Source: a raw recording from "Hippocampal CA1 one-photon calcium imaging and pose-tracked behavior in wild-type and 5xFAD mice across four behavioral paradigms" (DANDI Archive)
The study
The collection was made to ask how CA1 cells represent place, movement, objects and context across days, genotypes and treatments, in open-field and contextual-fear tasks. This is one recording of many, not chosen for what it shows.

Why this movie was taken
Wild-type male mouse H19, 7 months old and untethered to any drug condition in the record, freely explores a round 98 cm arena with black floor stripes of different widths, first of two sessions. A head-mounted miniscope views dorsal CA1 through a GRIN lens; viral GCaMP6s brightens as calcium rises in active neurons. Left: fluorescence, fixed contrast. Right: local dF/F above each pixel's 30th percentile, diffuse background removed, black 0 to white +42.7%; field-wide changes show only on the left. The clip spans 0 to 59.43 s, starting 524 s into the session; 178 frames, about 0.33 s apart, each averaging 10 raw frames, so faster changes are blurred. Pixels 2.53 µm; rigid motion correction; lossy compression. The animal is not visible. Scored behaviour: centre zone 0-25.6, 49.3-51.7 and 58.3-59.4 s, mostly by the wall otherwise; six short rearing bouts between 23.6 and 47.8 s; medium or narrow stripe visits before 22.5 s; 2 s mean speed 3-17 cm/s.

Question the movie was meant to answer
Which CA1 cells change their calcium signal, when and where in the field, and does this relate to the mouse's position, speed or rearing?

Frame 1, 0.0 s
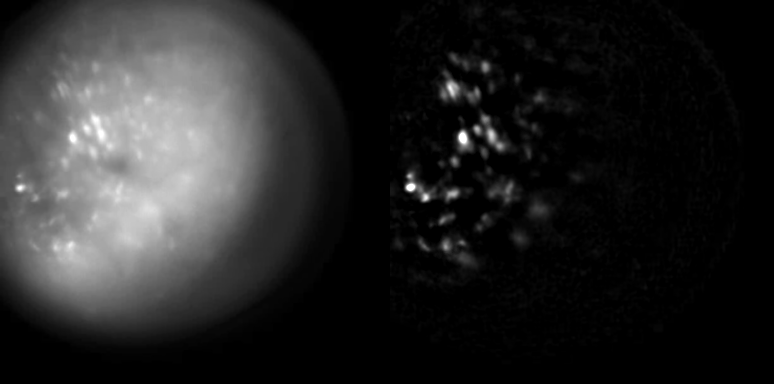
The cells here are neurons of dorsal CA1, probably mostly pyramidal cells packed in a thin layer beneath the GRIN lens. CA3 and entorhinal cortex excite them, while local interneurons keep firing sparse, so in other recordings each place cell fires mainly in one part of an arena and different subsets take turns as the animal moves. Spike bursts open voltage-gated calcium channels; GCaMP6s binds the incoming calcium and brightens, then fades over a second or more, so each signal reports recent bursts rather than single spikes. The experiment asks which cells become active as this mouse crosses the arena, moves along the wall or rears.

At the start, with the mouse scored in the centre zone, a scattered minority of cells already holds raised calcium. Two compact somata stand out in dF/F, one at the field's edge and one within a loose cluster, with a few dozen dimmer neighbours; the blurred patches are probably deeper cells or neuropil. Active cells occupy only one side of the field. The other side shows diffuse fluorescence without resolved somata, which could reflect focus, expression or lens coverage as easily as silence. One frame cannot separate rising from decaying transients, or tie any cell to place.

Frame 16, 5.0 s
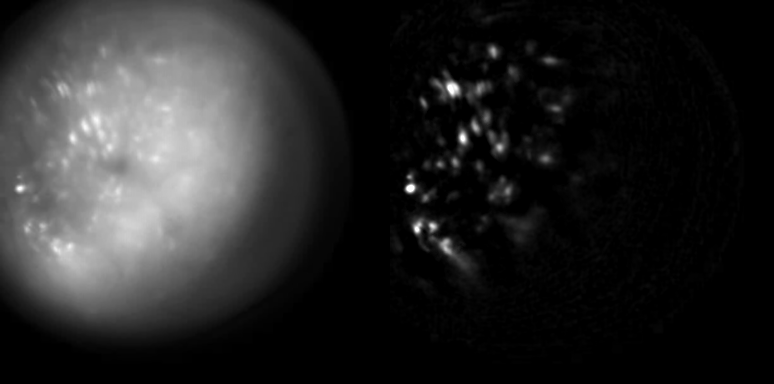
The active set of CA1 cells is turning over within seconds while the mouse remains scored in the centre zone. Two cells in the central cluster brighten by 0.7 s, then dim gradually over the next four seconds, a quick rise and slow decay that fits a spike burst followed by calcium clearance and GCaMP6s unbinding. The compact soma already bright beside them declines steadily, losing about a quarter of its raw signal, so its burst probably came before the clip. Around 4 s a cell in the upper cluster, already lit, brightens sharply again, and by 5 s several neighbours near the lower edge join, with a diffuse streak that may be out-of-focus processes or cells.

The bright edge soma barely changes: its raw signal rises until about 2 s and is only some 8% lower by 5 s, though saturation flattens it. Repeated bursting would explain that, as would an interneuron, an unhealthy calcium-loaded cell, or a glial cell, since CAG is a ubiquitous promoter (PMC8426581). Such staggered recruitment fits place cells handing over as the animal moves, but without its path within the zone, speed or internally generated sequences explain it equally well.

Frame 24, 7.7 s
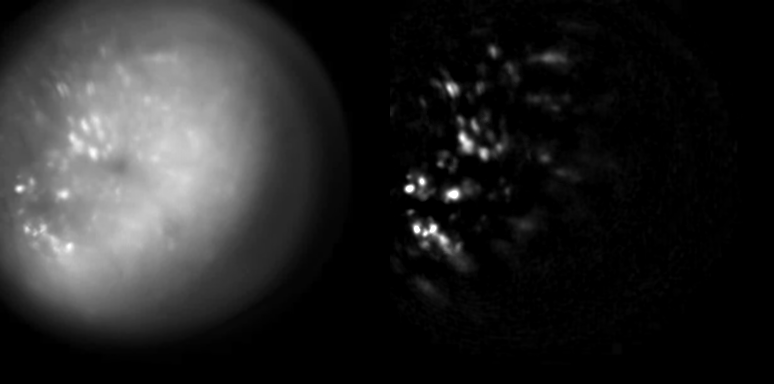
A further set of CA1 cells joins in two steps while the mouse is still scored in the centre zone, before any rearing. By 6.0 s a soma by the lower edge brightens strongly and stays bright, and a rosette beside the central cluster rises, then fades from about 6.7 s. The rosette spans roughly 60 µm, about three times a compact soma here, and one lobe is clearly lit by 5 s, about a second before the others peak and fade. It is therefore probably several neighbouring cells with overlapping activity and scattered light, rather than one defocused cell. Between 6.7 and 7.7 s a nearly dark soma below it switches on, along with cells in the central cluster and one beside the persistently bright edge soma.

The upper-cluster cell that brightened around 4 s dims only slowly, so lit cells mix recent bursts with older calcium. Near-simultaneous onsets in separate clusters suggest shared input, such as location or movement, rather than local spread, though 0.33 s averaging cannot order them finely. Centre-zone occupancy alone cannot explain the turnover.

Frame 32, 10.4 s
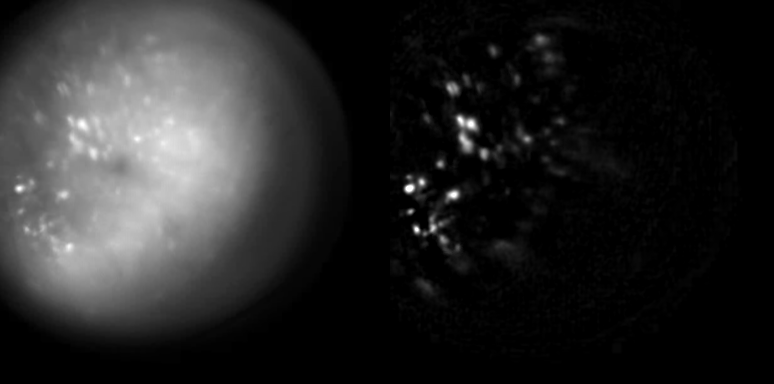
The CA1 population keeps handing over activity while the mouse remains scored in the centre zone, with no rearing. The lower-edge cells and the soma below the rosette dim gradually, as expected when bursting stops and calcium is cleared. Meanwhile a cell left of the central cluster brightens by 8.7 s and is fading by 10.1 s. In the central cluster one soma has been lit since about 8 s; its neighbour brightens sharply around 10.1 s, as a cell to their right rises.

From 9.4 s, thin branches fan out from the dimming lower-edge soma toward the soma below the rosette. They could be calcium-filled dendrites, perhaps of an interneuron because they run across the focal plane, but deeper fluorescence patterned by vessels or fibres could look similar.

One rosette lobe, the one that led the earlier rise, brightens alone from 9.1 s as the others fade, so it is probably a separate cell bursting again. Continued turnover within the zone could reflect finer position or speed, which zone scoring cannot separate.

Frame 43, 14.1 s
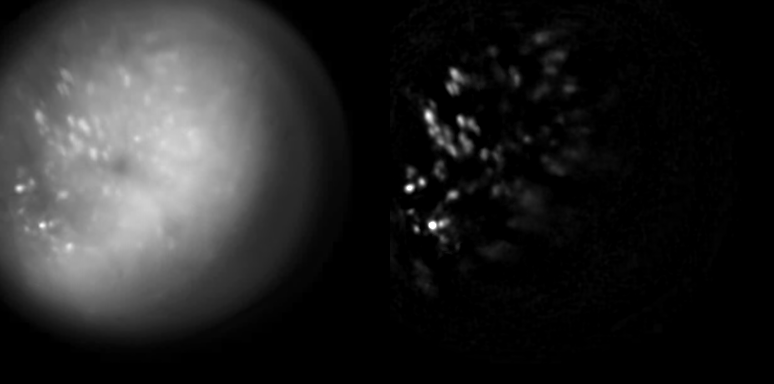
A cell at the hub of the branches beside the lower-edge cluster bursts strongly, which favours calcium-filled dendrites over patterned deep fluorescence. The compact soma brightens steeply by 11.1 s and stays bright through 14.1 s, while the branch toward the soma below the rosette weakens. This is not its first activity: a soma at the same site had burst by about 6 s and had lost roughly half its raw signal by 10.1 s, and the branches appeared during that decline. The order therefore gives no evidence that dendritic calcium came before somatic spiking; a second burst added to residual calcium fits as well, and two overlapping cells remain possible. A horizontally branching interneuron near the lens would fit, but so would basal dendrites of a pyramidal cell.

Among the other cells, a string left of the central cluster brightens together by 11.8 s and spreads toward that cluster by 14.1 s. A second upper-cluster cell joins at 13.4 s, while the central pair dims gradually and the neighbour of the persistent edge soma peaks around 11.8 s, then fades. Grouped onsets suggest shared input or, where blobs touch, scattered light. The mouse remains in the centre zone without rearing, so neither can explain the turnover.

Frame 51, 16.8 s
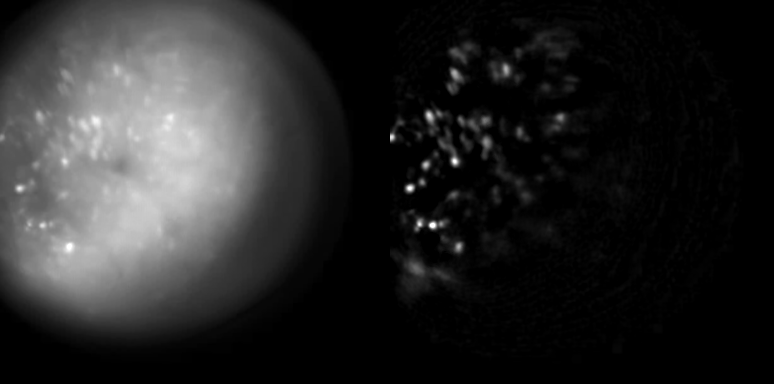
The CA1 population recruits another set of cells in two steps while the mouse remains in the centre zone, still before any rearing. By 15.1 s, calcium rises in a soma at the lower end of the string left of the central cluster, in a cell between it and the persistent edge soma, in a cell at the field margin, and in a lower-edge cell. The string-end soma is brightest around 15.4-15.8 s and then stays high, while most of the string dims. By 16.5 s a separate group joins beyond the upper and central clusters, and by 16.8 s a neighbour of the branch hub brightens.

These onsets skip between distant cells, which favours shared synaptic input over a spreading wave; position or speed could supply that input. The hub soma stays bright as its adjoining process fades, so its calcium probably outlasts the dendritic signal or it is still bursting. That does not settle whether it is an interneuron.

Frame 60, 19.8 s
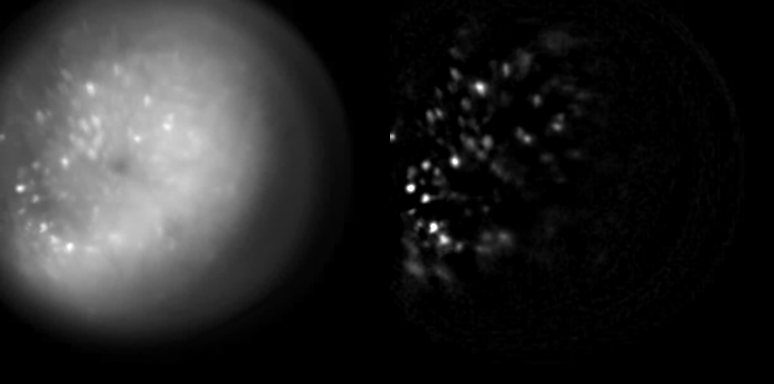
Some CA1 cells are bursting again while others join, so the turnover is not one strict sequence of single transients. The field-margin soma recruited around 15 s is brightest near 17.5 s and declines from 17.8 s. The string-end soma rises again by 17.8 s, and the persistent edge soma, which had been losing calcium, gains it again from 18.5 to 19.5 s; both fit a second calcium influx added to residual signal. That modulation makes a permanently calcium-loaded edge cell less likely.

New recruitment then skips across the field. A cell between the upper and central clusters appears by 18.8 s and is bright by 19.5 s, as the branch-hub group regains calcium and a neighbour below it switches on. A soma between this group and the edge soma also lights up, already rising at 18.8 s; a thin link from it toward older patches becomes clear only at 19.1 s. The patches were lit beforehand, so the link may be a proximal dendrite filling with the soma, or scattered light between cells; it gives no sign of dendritic calcium leading.

Near-simultaneous distant onsets again favour shared input. The mouse stays in the centre zone without rearing, so finer position, stripe visits or speed remain candidates.

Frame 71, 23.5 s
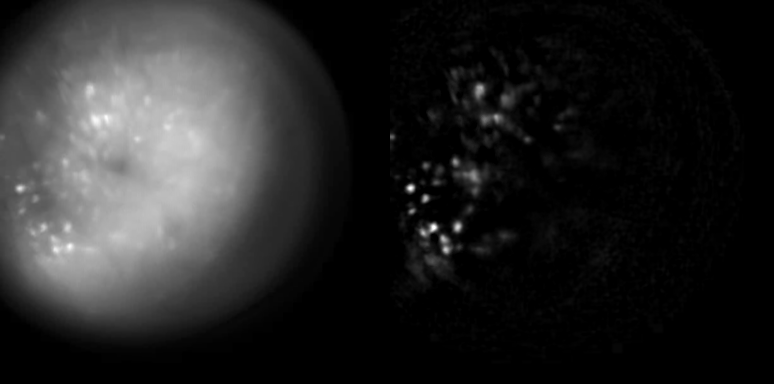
The CA1 population hands over again, this time just before the first scored rearing bout at 23.6 s. Much of the earlier set loses calcium: the string-end soma and the central-cluster cells dim gradually from 20.5 s, consistent with bursting having stopped. By 21.2 s a soma below the margin cell and another beside the lower-edge group brighten, and both are still lit at 23.5 s. A curved process near the margin group is clearest at 20.5 s and then fades, without resolving whose it is.

From 22.2 s a broad patch grows beside the string-end soma, and by 23.5 s a compact pair lights up between the upper and central clusters with a diffuse streak. The patch is probably deeper cells or neuropil. A small focus shift could contribute, but the pair also brightens in raw fluorescence while other somata stay sharp. These onsets precede rearing and fall near the end of the stripe visits; movement preparation, position or speed could supply the input, and one coincidence cannot separate them.

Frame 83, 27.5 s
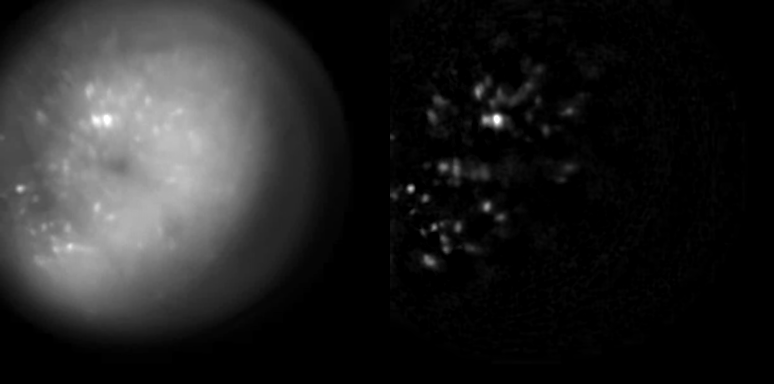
The CA1 pair between the upper and central clusters drives a strong burst that spans the first scored rearing and the mouse's exit from the centre zone at 25.6 s. Both somata brighten steeply from 23.5 to 24.8 s and together peak around 25.5 s, when the display saturates. By 27.5 s their summed signal has fallen by nearly half, the left one earlier, so they are probably separate cells sharing input. The rise is much larger than the fading around it, which makes a focus shift an unlikely explanation for the pair. A second rearing bout, by the wall at 26.2-26.7 s, falls within this decline and brings no new rise, which weakens a simple rearing response.

Other cells join: a soma below the central cluster lights up by 24.8 s, two more brighten in that cluster by 25.2-25.5 s, and several lower-edge somata fade. The broad patch gives way to these compact cells. Raw fluorescence also falls about 7% by 27.5 s, equally on the side without resolved cells, so focus, illumination or blood volume explains it better than less neuropil activity.

The pair was already rising before the first rearing was scored, so place and movement preparation remain confounded.

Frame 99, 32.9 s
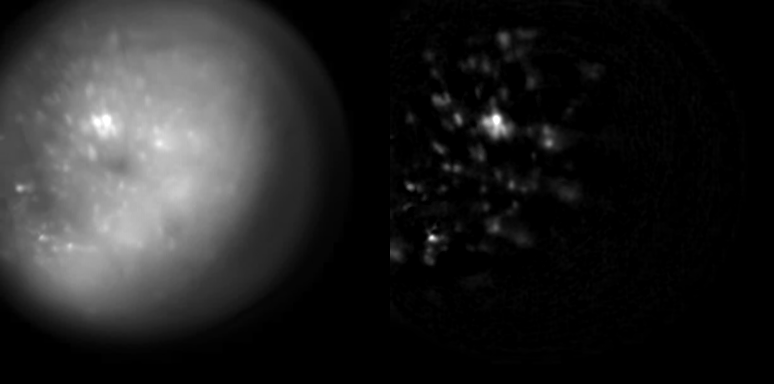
The pair between the upper and central clusters is active in two waves after the mouse leaves the centre zone. Its summed signal sinks to about 40% of the first peak by 28.9 s, with the right soma still lit, then climbs again from 31.6 s; by 32.9 s it is almost back to that peak and broader, as a lobe below joins. A second wave cannot be GCaMP6s decay from the first, so the cells are bursting again, helped by an added cell or scattered light. It begins by the wall, with no rearing scored between 29.0 and 34.3 s and the mouse slow at 3-4 cm/s. That argues against a signal tied to the centre zone, to rearing or to fast movement, but not against a location near the wall.

Elsewhere the handover continues. Two adjoining central-cluster somata brighten again and peak around 28.2-29.2 s, overlapping the third rearing bout (28.4-29.0 s), but the first starts rising by 27.9 s and both had risen at 25.2 s without one. Between 30.2 and 31.2 s a lower-edge soma switches on with short radiating processes, probably calcium-filled proximal dendrites.

A compact soma near the field margin dims as broad patches appear, so a slight focus change may contribute, but it would not easily explain the staggered onsets.

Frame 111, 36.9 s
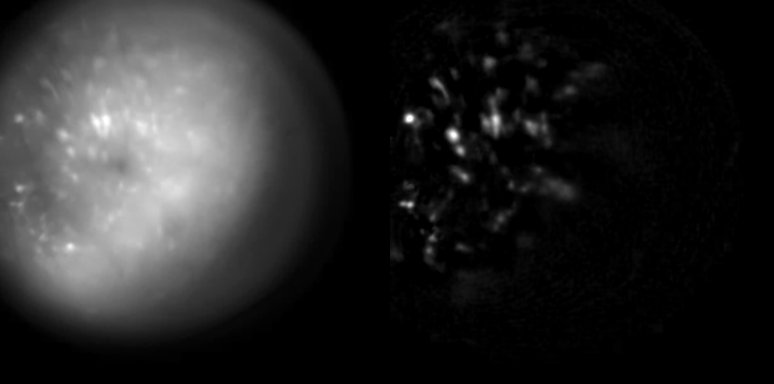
The second wave of bursting in the CA1 pair between the upper and central clusters peaks and winds down as a new set of cells takes over. The pair is strongest from 33.6 to 34.9 s, then dims steadily through 36.9 s by the wall, as expected if bursting weakens and calcium is cleared. The fourth rearing bout (34.3-35.6 s) starts only after this peak is reached and the decline begins within it, so rearing does not drive the wave, although movement leading up to it could contribute. The decline does not coincide with a zone change either.

Recruitment is staggered. A soma to the pair's left climbs from 33.6 s and is bright by 34.2 s, just before the bout; an upper-cluster cell and one below that soma rise by 34.9 s, within it. A margin soma near the edge soma jumps at 35.9 s and another farther along the margin at 36.3 s, after it ends; the latter is intensely bright by 36.9 s, when the first soma brightens again and a cell touching it joins. A curved process lights up at this last step, probably a calcium-filled dendrite, but its parent cell is unresolved. The lower-edge soma with radiating processes fades.

A broad patch right of centre swells to about 34.9 s and then fades, probably deeper cells or neuropil. Distant onsets before, during and after the bout favour shared input not locked to rearing.

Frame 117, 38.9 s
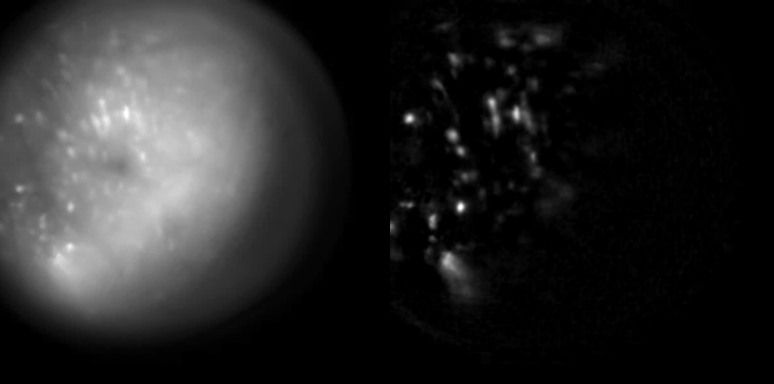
Another CA1 subset takes over while the mouse is by the wall, and the clearest newcomer looks like a branching process as well as a cell body. Beside the lower-edge cluster, a faint diffuse patch is already present at 36.9 s. A bright point forms at its tip by 37.9 s, and by 38.9 s a fan of streaks spreads from it, visible in raw fluorescence too. Calcium in a soma and its diverging dendrites would fit, as would a deeper fibre bundle or neuropil. I cannot tell whether it belongs to the earlier branch-hub cell.

Above it, a compact soma switches on at 38.3 s and is intensely bright by 38.9 s, a steep rise typical of a spike burst, and another lower-edge cell follows from 38.6 s. A soma right of the fading pair had already climbed from 37.3 s. The field-margin soma and the touching cells dim only gradually, consistent with calcium clearance. The fifth rearing bout (37.2-38.0 s) overlaps the earlier of these rises, but the steepest ones come after it, so the staggered, distant onsets favour changing input without tying these cells to rearing or a particular place.

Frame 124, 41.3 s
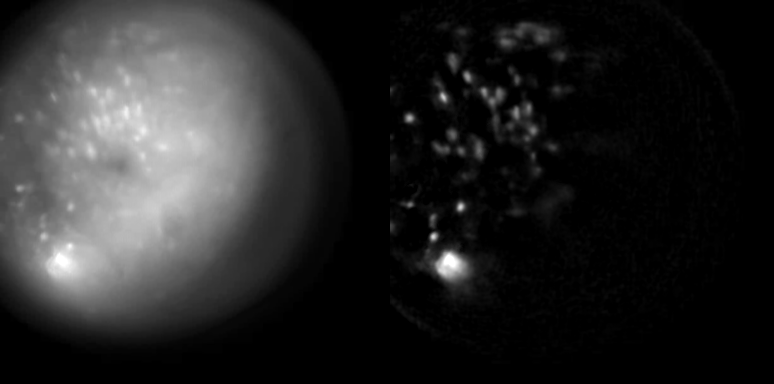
The source beside the lower-edge cluster becomes the strongest calcium signal in this part of CA1. Its fan fills in from 39.6 s, and by 40.3 s it is a broad, near-saturated patch that stays bright through 41.3 s, with a matching rise in raw fluorescence. It is several times wider than nearby somata and the separate streaks have merged, so my soma-with-dendrites reading now looks less likely. A strongly bursting out-of-focus cell, or several co-active cells or processes with scattered light, fits better. Sharp neighbouring somata argue against a large focus shift.

A second set then joins. From 40.6 s, calcium rises in cells left of and above the central cluster. By 41.0 s a small soma above the patch and an elongated cell farther up brighten, and a very faint curved process appears near the field margin, leading to a margin soma that has stayed lit since about 36 s; it is probably a dendrite. The compact soma recruited at 38.3 s dims gradually, consistent with clearance. The clustered onsets suggest shared input. No rearing is scored after 38.0 s, so rearing cannot account for them; the mouse is by the wall and faster in 40-42 s (about 10 cm/s), so position or speed could.

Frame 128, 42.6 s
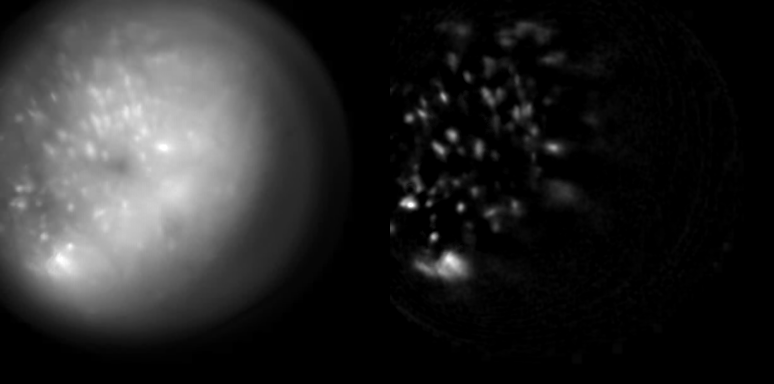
The CA1 population enters a broader recruitment than the recent handovers, with many cells gaining calcium within about a second. An elongated cell left of the central cluster brightens first, by 42.0 s. Weak signals then appear in the previously quiet area between the central and lower-edge clusters and grow to 42.6 s, while a soma right of the central cluster climbs steadily. The steepest change is at the field margin, where a soma already moderately lit jumps with touching neighbours between 42.3 and 42.6 s. The process leading from this soma brightens in the same step, and so do a second soma nearby and its branches, so neither dendrites nor somata can be said to lead.

The large lower-edge source dims only slightly while a streak beside it strengthens separately, which favours several active cells or processes over one defocused cell.

Raw fluorescence doubles locally at the margin soma, but the whole field, including the side without resolved cells, also brightens about 4% in that step, so an optical or blood-volume change may exaggerate the synchrony. No rearing is scored here and the mouse is slowing by the wall, which leaves location or movement as candidates for shared input.

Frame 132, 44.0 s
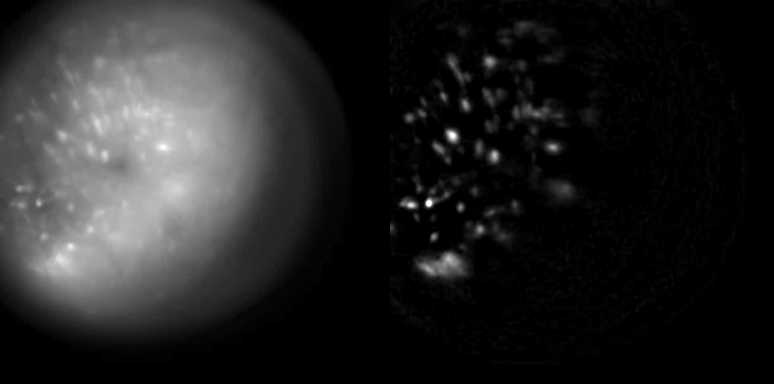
A compact soma near the field margin now bursts with branches diverging from it, making it their likely parent. Soma and nearest branches first appear together at 42.6 s, at similar faint levels; the soma then climbs steeply to near saturation by 43.3-43.6 s and stays there, while the branches peak by 43.0-43.6 s and weaken slightly by 44.0 s. Dendrite and soma thus start within one 0.33 s frame, so the movie cannot say where the burst began; the later divergence fits thin processes clearing calcium sooner than the soma. The separate curved process beside them leads to the neighbouring margin soma, which is now dimming.

Two central-cluster somata climb together, peaking around 43.3-43.6 s. By 43.6 s a cell above the lower-edge source and a row beyond the upper clusters join. The large lower-edge source also loses calcium, probably as its strong activity ends. Raw fluorescence falls 6-7% across the whole field by 44.0 s, even where no cells resolve, so that common change is probably not neuronal; the local changes go in both directions and amount to another handover. With no rearing scored and the mouse still by the wall, neither explains its timing.

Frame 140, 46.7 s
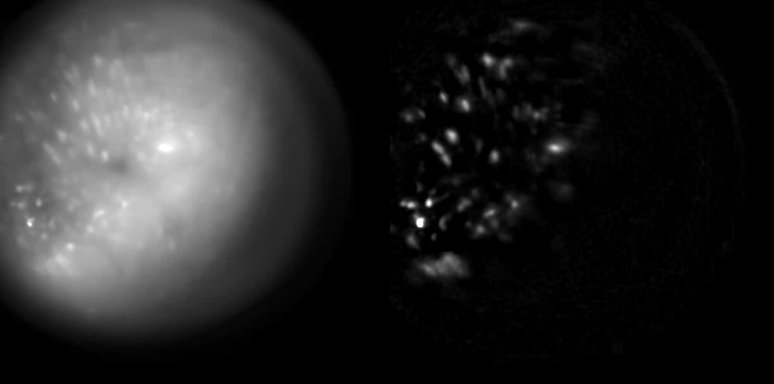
A field-margin soma fires one of the steepest bursts of the clip as the last rearing bout begins at 45.6 s, while neighbouring CA1 cells hand over at a slower pace. It is dark at 45.3 s, lit by 45.7 s and saturated by 46.3-46.7 s, as the soma with the branches nearby loses calcium slowly. It is the neighbour of the branch hub that burst at 16.8 s, when the mouse was in the centre zone and no rearing was scored. The close timing with this bout is therefore suggestive at most, and one onset cannot establish a rearing response. No measurable sideways shift accompanies the jump, which is also clear in raw fluorescence.

Left of the central cluster, an elongated source brightens to about 45.3 s and then dims. Its upper lobe leads and its lower lobe catches up, so it is probably two adjoining cells, or a soma with a proximal dendrite. The soma right of that cluster instead climbs steadily, suggesting sustained bursting, with a halo that is probably scattered light. By 46.3 s weak sources appear between the margin and lower-edge clusters.

The mouse is by the wall and moving at about 5 cm/s, so position could drive these onsets as well as rearing.

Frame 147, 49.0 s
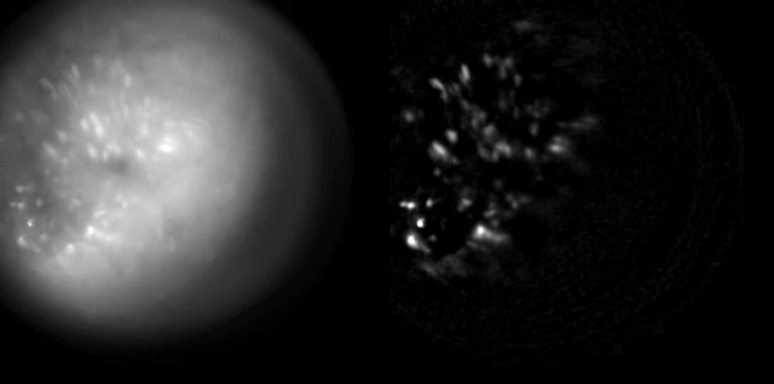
CA1 activity passes to two neighbouring groups during the last scored rearing bout, which ends at 47.8 s, and then to the central cluster just before the mouse re-enters the centre zone at 49.3 s. Below the saturated margin soma, another soma climbs from 47.0 s and is intensely bright by 48.3 s, with a short tapering process that is probably a proximal dendrite. Over the same second, a source on the inner side of the lower-edge cluster brightens steeply and extends a tail, while the large lower-edge source keeps fading. The previously saturated soma declines slowly, as calcium clearance predicts.

Two somata join beside the central cluster by 47.3 s. At 49.0 s several more brighten there within one frame step, also in raw fluorescence, roughly doubling that cluster's signal. The image neither shifts nor loses sharpness at that step, so near-simultaneous bursting is the likelier reading; a slight defocus is more plausible around 47.3-47.7 s, when the whole field dims. Shared input tied to approaching the centre could explain the 49.0 s onsets. New cells appear no faster during the bout than elsewhere in the clip, so these onsets do not isolate a rearing response.

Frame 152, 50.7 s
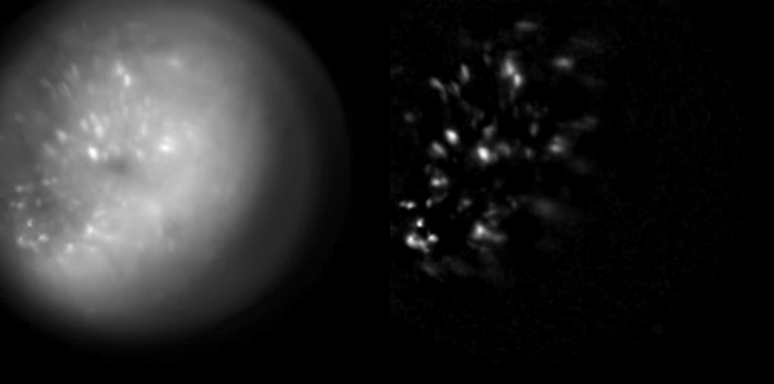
A compact CA1 subset takes over as the mouse re-enters the centre zone at 49.3 s. Left of the central cluster, a soma already rising at 49.0 s saturates by 49.7 s. A central-cluster soma climbs mostly after entry, becoming intensely bright by 50.0-50.4 s and staying so, and an upper-cluster pair builds through 50.7 s. These sustained somatic rises, also clear in raw fluorescence, fit spike bursts driven by shared input; position is a good candidate, but speed is not excluded and one entry cannot establish tuning.

Near the field margin, another small soma brightens by 50.0 s as the previously saturated one dims. Above that group, two touching sources appear by 49.7 s with a curved process below them, probably a dendrite, which weakens by 50.7 s.

The central cluster as a whole keeps the higher level it reached at 49.0 s: cells that lit then fade gradually over the next seconds, as GCaMP6s decay predicts, while the newly active soma takes over. That persistence makes slight movement an unlikely cause of the earlier one-step recruitment.

